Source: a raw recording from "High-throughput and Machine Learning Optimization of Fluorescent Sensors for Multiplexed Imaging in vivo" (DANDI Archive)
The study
The project optimizes genetically encoded calcium indicators and asks how well they report neuronal activity in living mice. Neurons in primary visual cortex expressed one green or red sensor; several fields and depths per mouse were filmed by two-photon microscopy, during spontaneous activity (green) or drifting-grating visual stimulation (red).

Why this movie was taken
It is one of many recordings in the collection and was not chosen for what it shows. Mouse C01 (labelled Control, P90) expressed the red sensor jRGECO1a, which brightens as calcium rises with firing; site 1, field 4, 200 um deep, 1100 nm excitation. Left panel: fluorescence in gray, fixed contrast. Right panel: same field as dF/F against each pixel's 25th percentile in this clip, lightly smoothed, from -7.7% (black) to +100% (white); fine flickering grain is noise. The clip is a 59.6 s excerpt (raw frames 7151-8950 of 9640, 30 Hz), 12 raw frames averaged per frame, so 0.4 s per frame; faster events are blurred. Grating times and directions are not in the file. No motion or bleaching correction. Scale not recorded; the picture may be rotated or mirrored.

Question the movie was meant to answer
Does jRGECO1a fluorescence change in this field during the visual stimulation session, and if so where, when and by how much?

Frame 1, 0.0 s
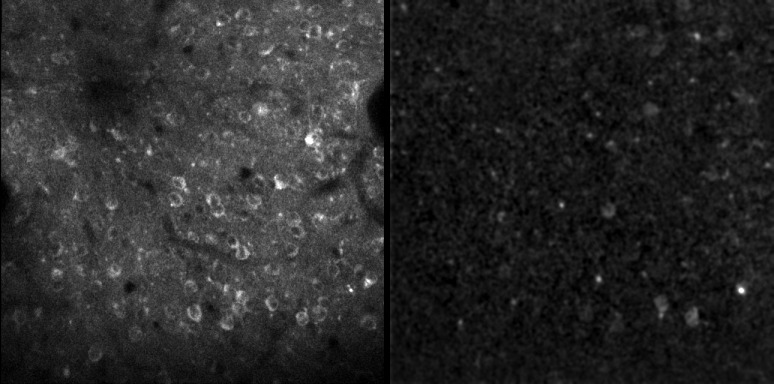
These are neurons of mouse primary visual cortex, probably layer 2/3 at 200 µm, embedded in a neuropil of dendrites and axons and crossed by blood vessels, which appear as dark, unlabelled gaps. Most labelled somata are rings because jRGECO1a fills the cytoplasm and is largely kept out of the nucleus. When a neuron fires, voltage-gated channels admit calcium. Calcium-bound calmodulin in the sensor then grips its partner peptide and brightens the red fluorophore, and the signal fades as pumps and buffers clear the calcium. In V1, many neurons prefer particular grating orientations or directions, so the stimuli should recruit scattered subsets rather than the whole field.

At this moment the population is mostly near its baseline, with sparse activity. A few somata are modestly raised in dF/F, including two neighbouring ring-shaped cells in the lower part of the field and one near its centre, consistent with recent firing. The strongest change is in a tiny spot beside a bright cell, perhaps a dendrite or axonal swelling cut in cross-section. The brightest soma in raw fluorescence shows no comparable rise, so its brightness probably reflects sensor load or high resting calcium rather than a current response. Whether a grating is on is unknown.

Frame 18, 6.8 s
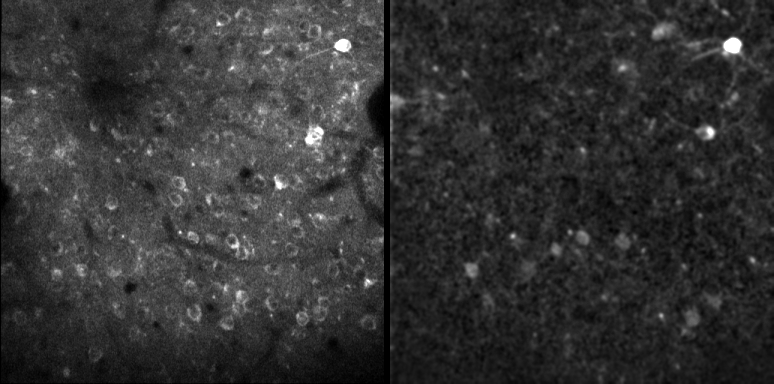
The population passes from scattered, modest responses through one paired event to a much broader activation. A ring-shaped soma near the centre brightens by 2.4 s and is still raised at 3.2 s, when two cells on the large-vessel side join it. One of these is the persistently bright soma itself. At 3.6 s both are strongest and their dendrites light up, as expected if back-propagating action potentials open dendritic calcium channels. The bright soma rises by only about 30% dF/F, so it does fire, but its high resting fluorescence makes the fractional change look small. The dendrites have mostly faded by 4.0 s and the somata by 5.6 s, as firing stops and calcium is cleared.

A dim ring near the vessel side starts at 6.4 s and reaches the top of the dF/F scale at 6.8 s with its dendrites, so its peak is at least 100% and probably a spike burst. A cell beside the bright soma rises with a thin process, several lower somata rise modestly, and neuropil lifts across the field by about 7%. A grating or arousal could recruit these cells together. Resting rings and vessels keep their places, so this is shared calcium entry rather than brain movement.

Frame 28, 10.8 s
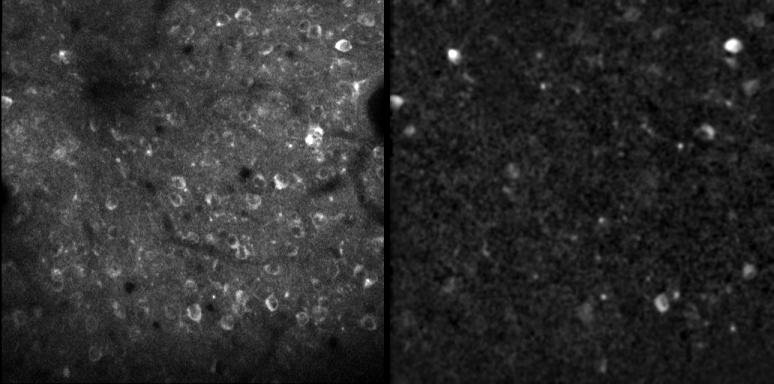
Many neurons are now active together, with staggered onsets, over a sustained lift in neuropil that lasts from 6.8 to about 10.4 s. A lower ring-shaped cell surges by 7.6 s with two thin dendrites, peaks at 8.0 s and then declines but stays raised. At 8.4 s a triangular neuron abutting the large vessel lights up with several thick dendrites and halves within about 1 s. A cell at the opposite edge, modestly raised since 6.8 s, surges at 8.8 s. Another lower cell rises from 9.2 s and peaks at 10.0 s, and one beyond the dark vessel shadow fires at 9.2 s and again, more strongly, from 10.4 s. The cell beside the bright soma stays high until 10.0 s, with a second peak at 9.2 to 9.6 s. Different cells starting at different times within one shared episode would fit one visual drive reaching cells with different tuning, or an aroused state; the missing stimulus times prevent a choice.

The cell peaking at 10.0 s loses most of its signal within 0.8 s, showing how quickly calcium and sensor can recover. The neuron near the vessel, still near the top of the scale after 4 s, therefore probably kept spiking. Its dendrites have faded by 10.8 s, so its calcium is probably starting to fall.

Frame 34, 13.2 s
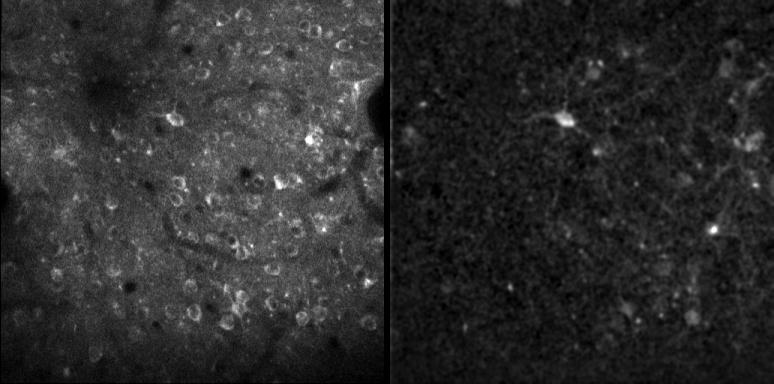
A neuron whose soma lies outside the focal plane probably fires here, revealing itself through its dendrites. At 11.2 s several thin branches rise together, brighten by 11.6 s, are faint at 12.0 s and almost gone by 12.4 s. They converge on a hub without a bright soma, so this may be basal dendrites of a cell just above or below, or a branch point of a deeper neuron's apical dendrite. Near-simultaneous calcium entry along separate branches fits back-propagating spikes or a dendritic calcium spike better than local synaptic input; surrounding somata stay steady, arguing against focal shift.

Activity then moves on. Two somata rise modestly from 12.0 and 12.4 s, while the neuron near the vessel decays gradually to faint by 13.2 s, consistent with its firing having stopped or slowed. At 13.2 s a neuron beside the dark vessel shadow abruptly joins, soma and dendrites together. A compact spot, brighter since 12.8 s, now has faint processes leading toward it, perhaps another dendrite crossing the plane.

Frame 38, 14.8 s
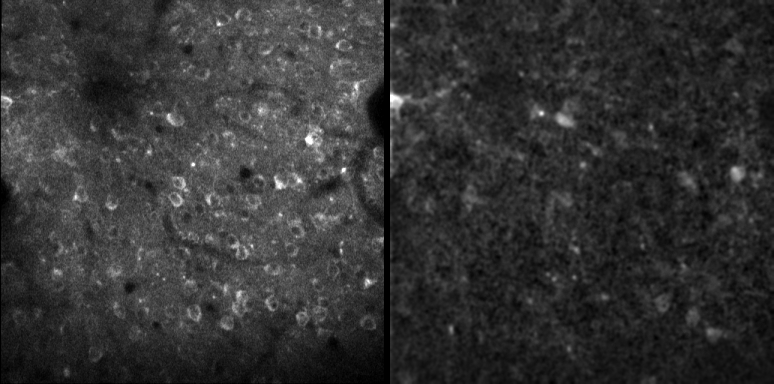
The neuron beside the vessel shadow finishes a brief burst, and its compartments recover at different rates. Its soma and at least three dendrites are strongest at 13.6 s. By 14.0 s the dendrites have largely faded, while the soma declines more slowly and is still moderately raised at 14.8 s. Thin dendrites have more membrane for their volume, so they probably extrude calcium faster than the soma once spiking slows. A spot on or beside one dendrite appears at 14.4 s and outlasts this decline. It may be a local input or a separate neurite.

The compact spot noted earlier becomes an elongated process at 14.0 s before fading, supporting a dendrite crossing the plane. A lower cell rises at 14.4 s and is already weaker at 14.8 s. An edge neuron then surges with a dendrite reaching toward the vessel shadow, while neuropil lifts across much of the field, from about 2 to 8% between 14.0 and 14.8 s. This resembles the lift that began at 6.8 s, about 8 s earlier, so shared input, perhaps a new grating, is the likelier cause; in other recordings V1 neuropil is strongly modulated by moving gratings (PMC5519560).

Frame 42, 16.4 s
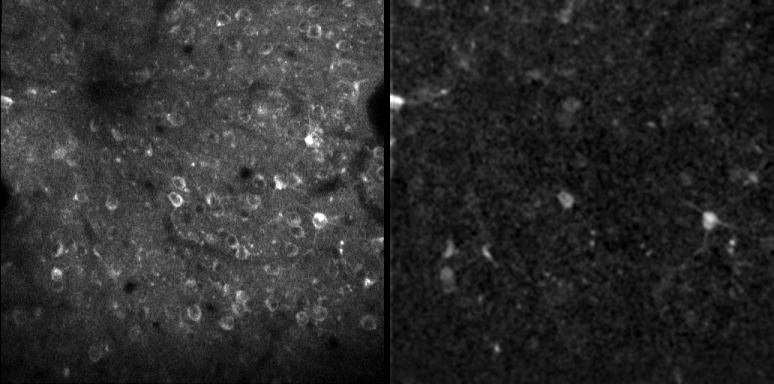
Activity passes to a new, still sparse set of neurons while the edge neuron keeps its calcium high. Its soma stays near the top of the dF/F scale throughout, probably through continued spiking, and a spot along its dendrite's path brightens at 16.0 s. This could be a local dendritic signal or a crossing neurite.

The neuropil lift falls from its peak by 15.2 s but holds at a lower level until about 16.0 s, so the shared drive probably weakens rather than stopping at once. A central ring-shaped neuron builds calcium from 15.6 s and is still raised at 16.4 s, with its dim nucleus preserved, as expected for cytoplasmic sensor. Two neighbours toward the dark, lower side of the field respond in sequence, one by 15.6 s and the other by 16.0 s, before weakening, so even adjacent cells receive or use this drive differently.

At 16.4 s a neuron on the large-vessel side abruptly lights up, with several dendrites radiating from its soma. That pattern again fits a spike burst invading the dendrites; the surrounding tissue remains quiet, arguing for selective firing.

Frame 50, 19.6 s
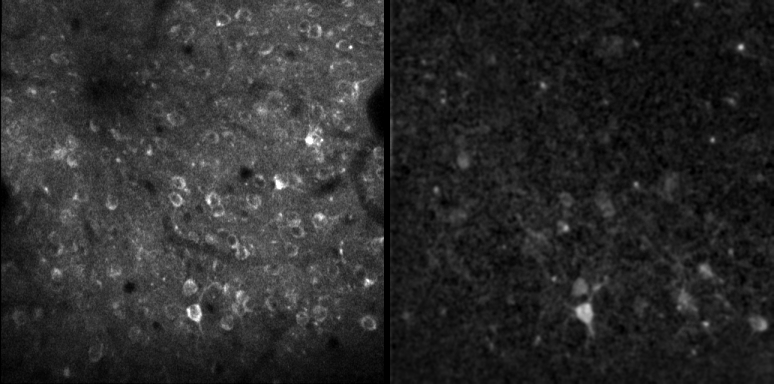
The network winds down, stirs weakly, falls nearly silent and then recruits a local cluster of neurons together. The neuron on the large-vessel side loses most of its dendritic signal by 17.6 s, while its soma declines gradually and is faint by 19.2 s. This repeats the faster dendritic recovery seen earlier, although a few late spikes may have prolonged the somatic signal. The edge neuron is already dimmer at 16.8 s and nearly gone by 17.6 s, and the central ring-shaped cell also returns near baseline by then. Beside the vessel-side neuron, a string of small spots stays active, one strongest at 18.4 s, probably a beaded axon or a dendrite crossing the plane. At 18.0 to 18.4 s two other somata rise modestly, and a faint fan of branches appears without a soma, probably a cell just out of the plane.

At 19.2 s few cells are active. By 19.6 s a lower ring-shaped neuron surges with several dendrites, while its immediate neighbour and at least three cells nearby rise more weakly. Their joint onset suggests shared drive. It comes only about 5 s after the rise at 14.4 s, whereas the two field-wide rises so far were about 8 s apart, and it stays local, so spontaneous activity or a response to a stimulus ending is as plausible as a new grating.

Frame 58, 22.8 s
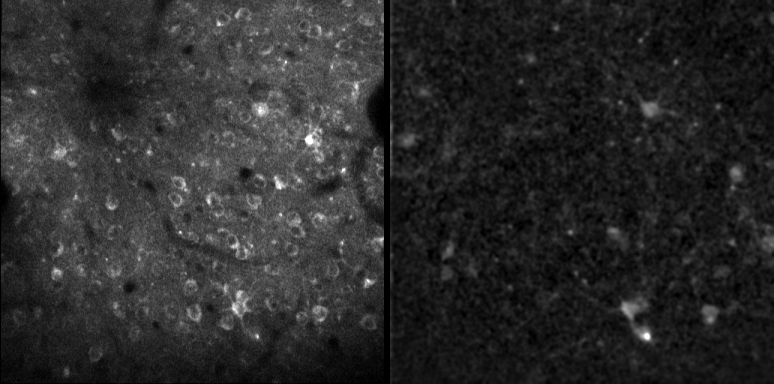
The cluster's shared activation proves brief, and after a lull with only single cells active a different set of neurons takes over. The strongest cell has lost its visible dendritic signal and much of its somatic signal by 20.0 s and is near baseline by 20.8 s, so its firing probably ended soon after onset. A lower edge cell stays raised at 20.0 s, then also recovers.

During the lull, the central ring-shaped neuron active around 16 s fires again, peaking at 20.4 s. Another central cell builds modestly to 21.6 s before weakening, as does a lower cell on the large-vessel side.

From 22.0 to 22.4 s a lower neuron responds along with a process leading from its soma. At 22.8 s a compact spot at the far end of that process approaches the top of the dF/F scale, exceeding the soma. This could be local dendritic calcium entry, a second neurite, or a dim baseline inflating dF/F. Another neuron, near the persistently bright soma, then lights up abruptly with short dendrites, again suggesting a burst. This renewal comes about 8 s after the rise at 14.4 to 14.8 s, the same spacing as before it, though neuropil is still largely quiet.

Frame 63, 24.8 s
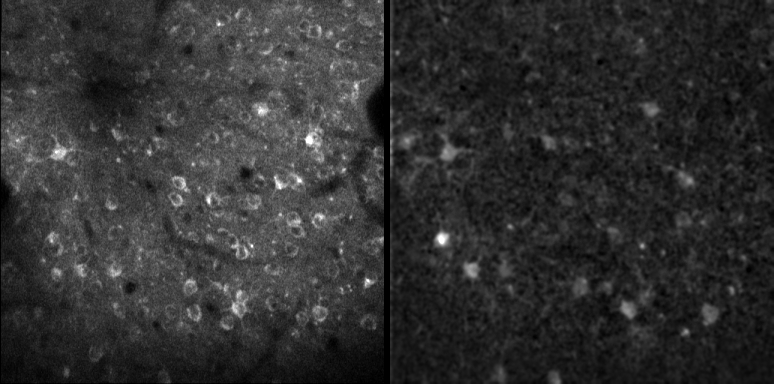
Activity drains from one set of neurons and passes to another, ending in a second wave of recruitment. The neuron near the persistently bright soma keeps gaining calcium to 23.2 s and holds it to 23.6 s. Its dendrites fade by 24.0 s while the soma stays bright, then declines through 24.8 s. This again fits a burst whose calcium clears faster from thin dendrites. The lower neuron, its process and the far spot all weaken by 24.0 s; their similar decay suits one cell but does not exclude a second neurite.

Two nearby somata peak briefly around 23.2 to 23.6 s, and two bottom-edge cells join at 24.0 s, one with a dendrite.

At 24.8 s a cell opposite the large vessel surges with several dendrites, and a compact soma below it nears the top of the scale. A neuron close by rises at 24.4 s and is already fading as another beside it jumps from baseline at 24.8 s, and neuropil lifts with other scattered cells. Coming only 2 s after activity returned at 22.8 s, this wave is better read as a later part of the same active period than as a separate event, so the broad rises keep a spacing of about 8 s.

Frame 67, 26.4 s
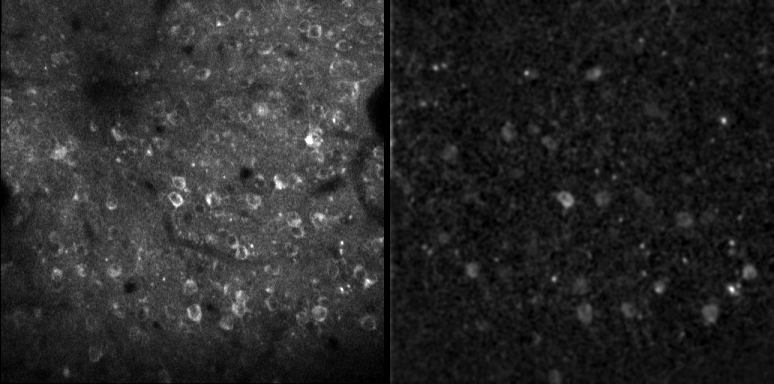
The second joint recruitment breaks up quickly, leaving neurons to fire at staggered times. A lower cell on the large-vessel side, already modestly raised, surges at 25.2 s along with several dendrites, one of them long. The dendrites have largely faded by 25.6 s while the soma stays bright, then declines. This again fits a burst followed by faster dendritic clearance. The compact soma is faint by 25.6 s, and the cell above it loses its dendritic signal before its soma fades.

A more central neuron peaks at 25.6 s, after its cluster partners, so it probably received further drive. A central ring-shaped neuron starts at 26.0 s and strengthens by 26.4 s with its nucleus dim, as expected for cytoplasmic sensor.

Near the vessel-side edge, one spot flares at 26.0 s and weakens as another below it brightens at 26.4 s. These may be axonal swellings or dendritic segments with separate signals.

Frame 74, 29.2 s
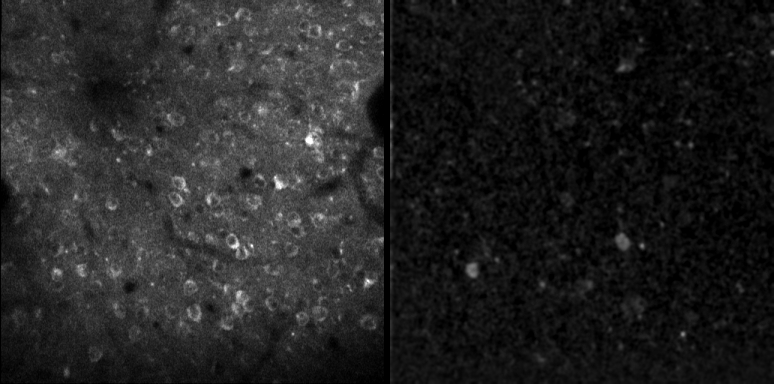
The network falls back toward baseline, then restarts with only a few neurons. The central ring-shaped cell is already dimmer at 26.8 s and faint by 27.2 s, so its firing was probably brief. Several lower somata fade more slowly, and the spot at the vessel-side edge loses its signal over the same time. With neuropil also low from 27.2 s and lowest at 29.2 s, shared drive to this patch has probably dropped, perhaps between gratings.

At 28.0 s a compact spot near the centre flares without an obvious soma and is weak by 28.4 s, suggesting an axonal swelling or a dendrite cut in cross-section. Meanwhile a lower neuron opposite the large vessel rises in steps from 28.0 to 28.8 s and remains bright at 29.2 s. This build-up suggests repeated spikes rather than one short burst.

At 29.2 s a ring-shaped neuron beside a thin capillary abruptly joins, with a faint process and an adjacent spot that may belong to another neurite. The quiet surroundings favour selective firing.

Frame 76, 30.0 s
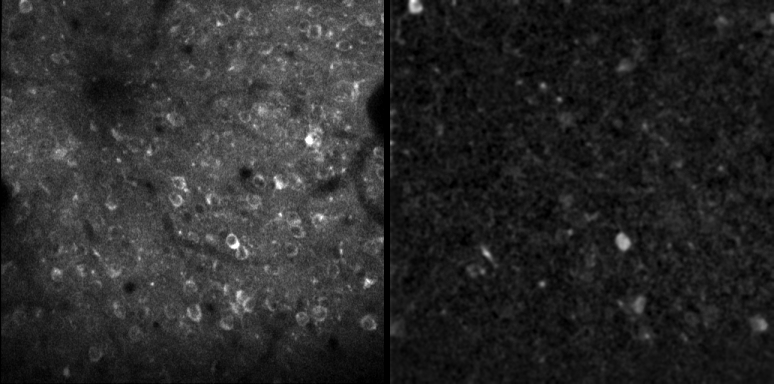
The restarted activity widens from a few neurons to a loose, partly simultaneous group. The ring-shaped neuron beside the thin capillary holds its signal at 29.6 s and strengthens by 30.0 s, probably through continued spiking. Its adjacent spot is gone by 29.6 s, so that spot was more likely a separate neurite than part of this cell. A lower neuron on the large-vessel side rises by 29.6 s and stays raised. Another near that edge joins at 30.0 s, as a neuron at the far corner jumps from baseline to a strong response within one frame.

The neuron that had built up in steps fades through 29.6 s, but a short process beside it brightens at 30.0 s. This may be a dendrite or a passing axon. Neuropil begins to lift, most on the vessel side, which could reflect shared input. The tissue around the corner cell holds still, so a dim cell becoming visible as it fires explains its appearance better than movement does.

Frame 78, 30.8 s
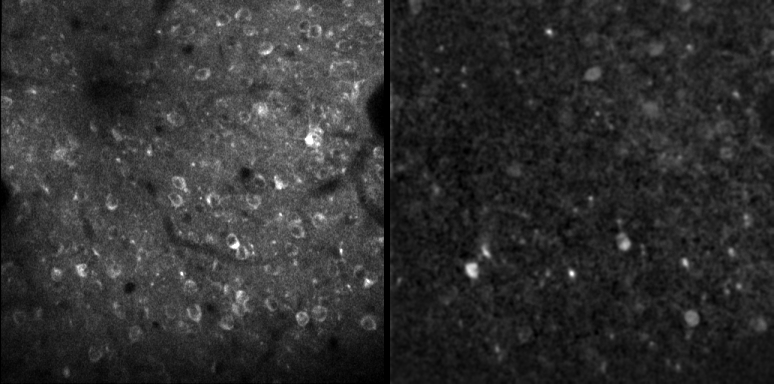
The neuron opposite the large vessel, which had faded after its stepwise build-up, fires again, now apparently as a burst. By 30.4 s its soma is near the top of the dF/F scale, with dendrites running out on several sides. By 30.8 s most of them have faded while the soma stays bright, the familiar faster dendritic clearance. The short process seen at 30.0 s lies in line with one dendrite, so it may belong to this cell, but it rose first and persists at 30.8 s, so a separate axon or local dendritic signal remains possible.

The ring-shaped neuron beside the thin capillary peaks near 30.4 s with a short process, then declines. The corner cell loses about 40% of its signal by 30.4 s and two thirds by 30.8 s, a decay that suits a brief burst read by this sensor, whose half-decay after grating offset is about 0.4 s in V1 (PMC4846379).

At 30.8 s a lower ring-shaped neuron strengthens, several somata and scattered spots rise, and neuropil lifts, about twice as strongly in the half near the large vessel. Shared input explains this best. The rise comes about 8 s after the renewal at 22.8 s, continuing the earlier spacing.

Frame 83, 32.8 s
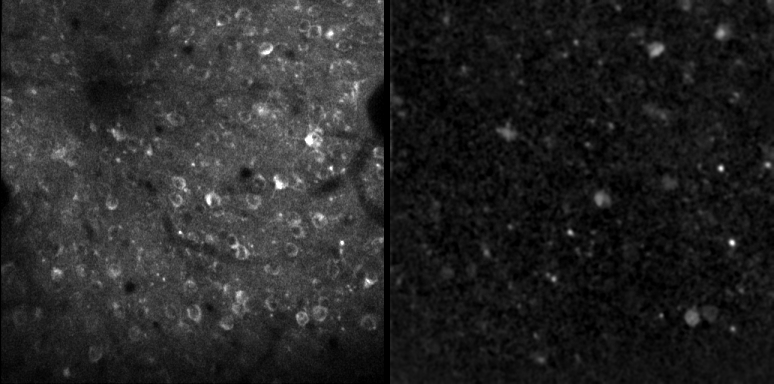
The recruitment that began at 30.0 s grows into a stronger, staggered wave and then drains away. At 31.2 s a neuron beyond the persistently bright soma reaches the top of the dF/F scale with several thin dendrites. These mostly fade by 31.6 s but a process reappears at 32.0 s while the soma stays bright, suggesting renewed spiking before it declines through 32.8 s. A nearby corner neuron follows at 31.6 s and peaks at 32.0 s. Two neighbours beside the dark vessel shadow also join by 31.6 s, one fading sooner. Neuropil peaks at 31.2 to 31.6 s, about 8 s after the previous wave, which keeps regularly repeated gratings plausible.

A central and a lower neuron stay raised but peak at 31.6 s and again, more weakly, at 32.4 s, whereas a string of small spots is clearest at 31.2 and 32.0 s. The tissue does not move, so this alternation is probably rhythmic firing in cells with different phase; in other V1 recordings jRGECO1a follows the 1 Hz cycle of a drifting grating (PMC4846379), though 0.4 s frames sample such a rhythm too coarsely to prove it. By 32.8 s the neuropil is quiet, with new signals mainly in two compact spots on the vessel side, probably neurites.

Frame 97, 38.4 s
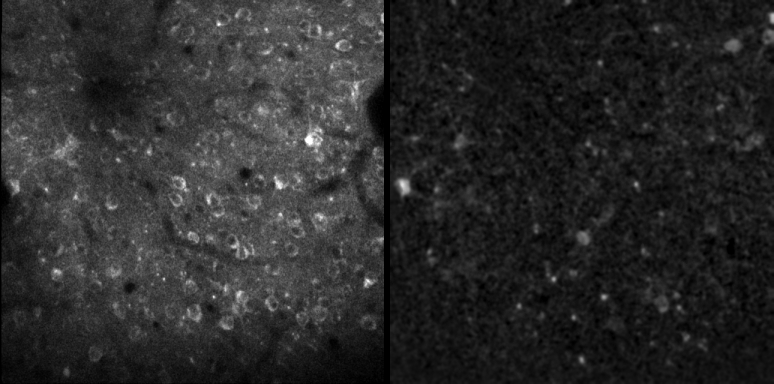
The wave runs down to a near-silent network, then a different, sparse set of neurons starts firing. The central neuron fades steadily and is close to baseline by 35.2 s, as expected when spiking has stopped. The neuron beyond the persistently bright soma instead dims to 34.0 s, brightens again at 34.4 s, then weakens by 35.6 s, suggesting a second bout of spikes. One lower vessel-side soma is raised from 33.2 to 34.4 s, and a compact spot flares at 34.0 s.

From 35.2 to 37.6 s mostly small spots remain, with one soma rising briefly at 36.8 s. Three spots seen at 32.8 s return to the same places at 36.4 s, as a shared axon firing again could do.

By 37.6 s a corner soma stirs with a process. By 38.4 s two corner neighbours, a central cell and, most strongly, an edge neuron opposite the large vessel are raised. The edge cell was already visible, though dim, before it fired, so this is a calcium rise. Neuropil also begins to lift, about 8 s after it did near 30.4 s. The lull therefore looks like the quiet half of a repeating cycle rather than a break in it.

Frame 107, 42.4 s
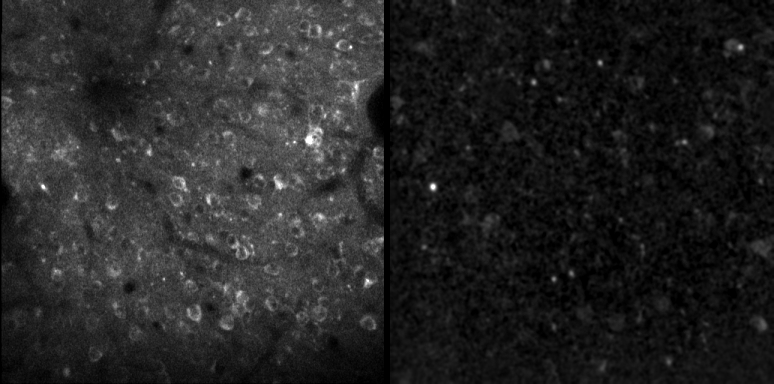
A neuron lying partly outside the focal plane probably fires a burst here, outlining its dendritic tree. Branches radiate by 39.2 s, and by 39.6 s they converge on a dim, roughly triangular body beside the persistently bright soma, suggesting a pyramidal cell. The branches vanish by 40.4 s, leaving only a faint trace of the body: again dendrites clear first.

Other neurons fire around the same time. A corner cell reaches the top of the dF/F scale at 39.2 s, then decays over about 3 s. A cell abutting the bright soma rises from 38.8 s, gains a process and peaks at 39.6 s before staying weakly raised. By 39.6 s a neuron near the vessel shadow joins, with a long process apparently leading toward the burst neuron's arbor, though the plane cannot show whether they connect. This cell fades by 41.2 s and returns at 41.6 s, suggesting renewed spiking.

An edge cell on the vessel side and a bottom-edge cell respond at 40.0 s and again more strongly at 41.2 s, when another vessel-side cell joins them. By 42.4 s they are weak, and a compact spot opposite the large vessel flares, probably a neurite.

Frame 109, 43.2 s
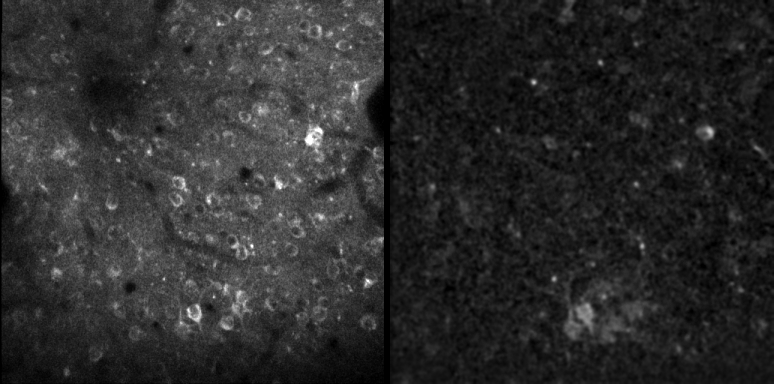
A local cluster of neurons near the darker lower side of the field becomes active together, along with the tissue around it. Two neighbouring somata there are modestly raised at 42.8 s. By 43.2 s a ring-shaped cell beside them brightens more strongly, with a thin process rising from its side, and so does an adjoining cell. A diffuse, patchy signal spreads across the first pair and the space between somata. Shared local input could raise calcium in nearby cell bodies and neuropil, but out-of-focus dendrites of one strongly firing neuron could also supply the haze. The rest of the field stays quiet, so whatever drives this cluster is confined to a small patch.

The cell abutting the persistently bright soma, weakly raised until now, jumps at 42.8 s and holds at 43.2 s, suggesting renewed spiking. A short process near the curved vessel stays raised over the same two frames. The compact spot is weak by 42.8 s and essentially gone by 43.2 s, so its signal was brief.

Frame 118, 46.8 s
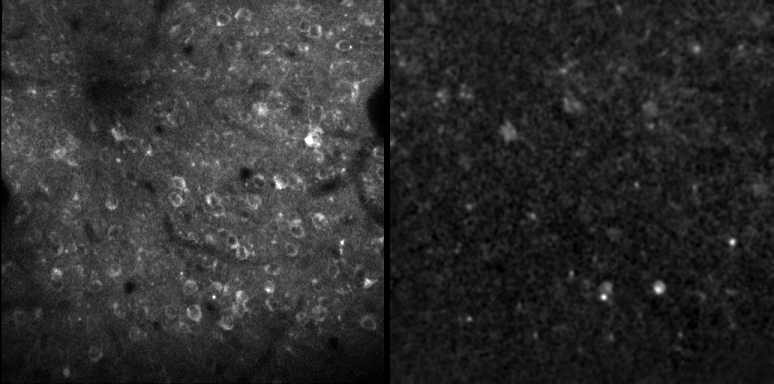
The clustered activity collapses quickly, and firing passes to other neurons. By 44.0 s the haze around the darker-side cluster has largely gone while its ring-shaped soma remains faintly raised, reaching near baseline by about 44.8 s. Thin dendrites or neuropil clearing calcium faster than a soma would explain this, without settling whose processes made the haze.

The cell abutting the persistently bright soma gains more calcium to a peak around 44.0 to 44.4 s, stays bright at 44.8 s and is faint by 45.6 s, suggesting about two seconds of sustained spiking. A corner neuron overlaps it, strongest near 44.8 s, before fading.

One lower soma fires at 46.0 s, dips at 46.4 s and brightens again at 46.8 s, probably two short bouts of spikes, while a second rises modestly from 46.4 s. A spot beside the second is bright at 45.6 s, weak at 46.4 s and back at 46.8 s, out of step with the soma, so it is probably a separate neurite. At 46.8 s several scattered somata rise modestly, including one near the vessel shadow, as neuropil starts to lift near the large vessel and across the upper field; shared input is likely, about 8 s after the last such rise.

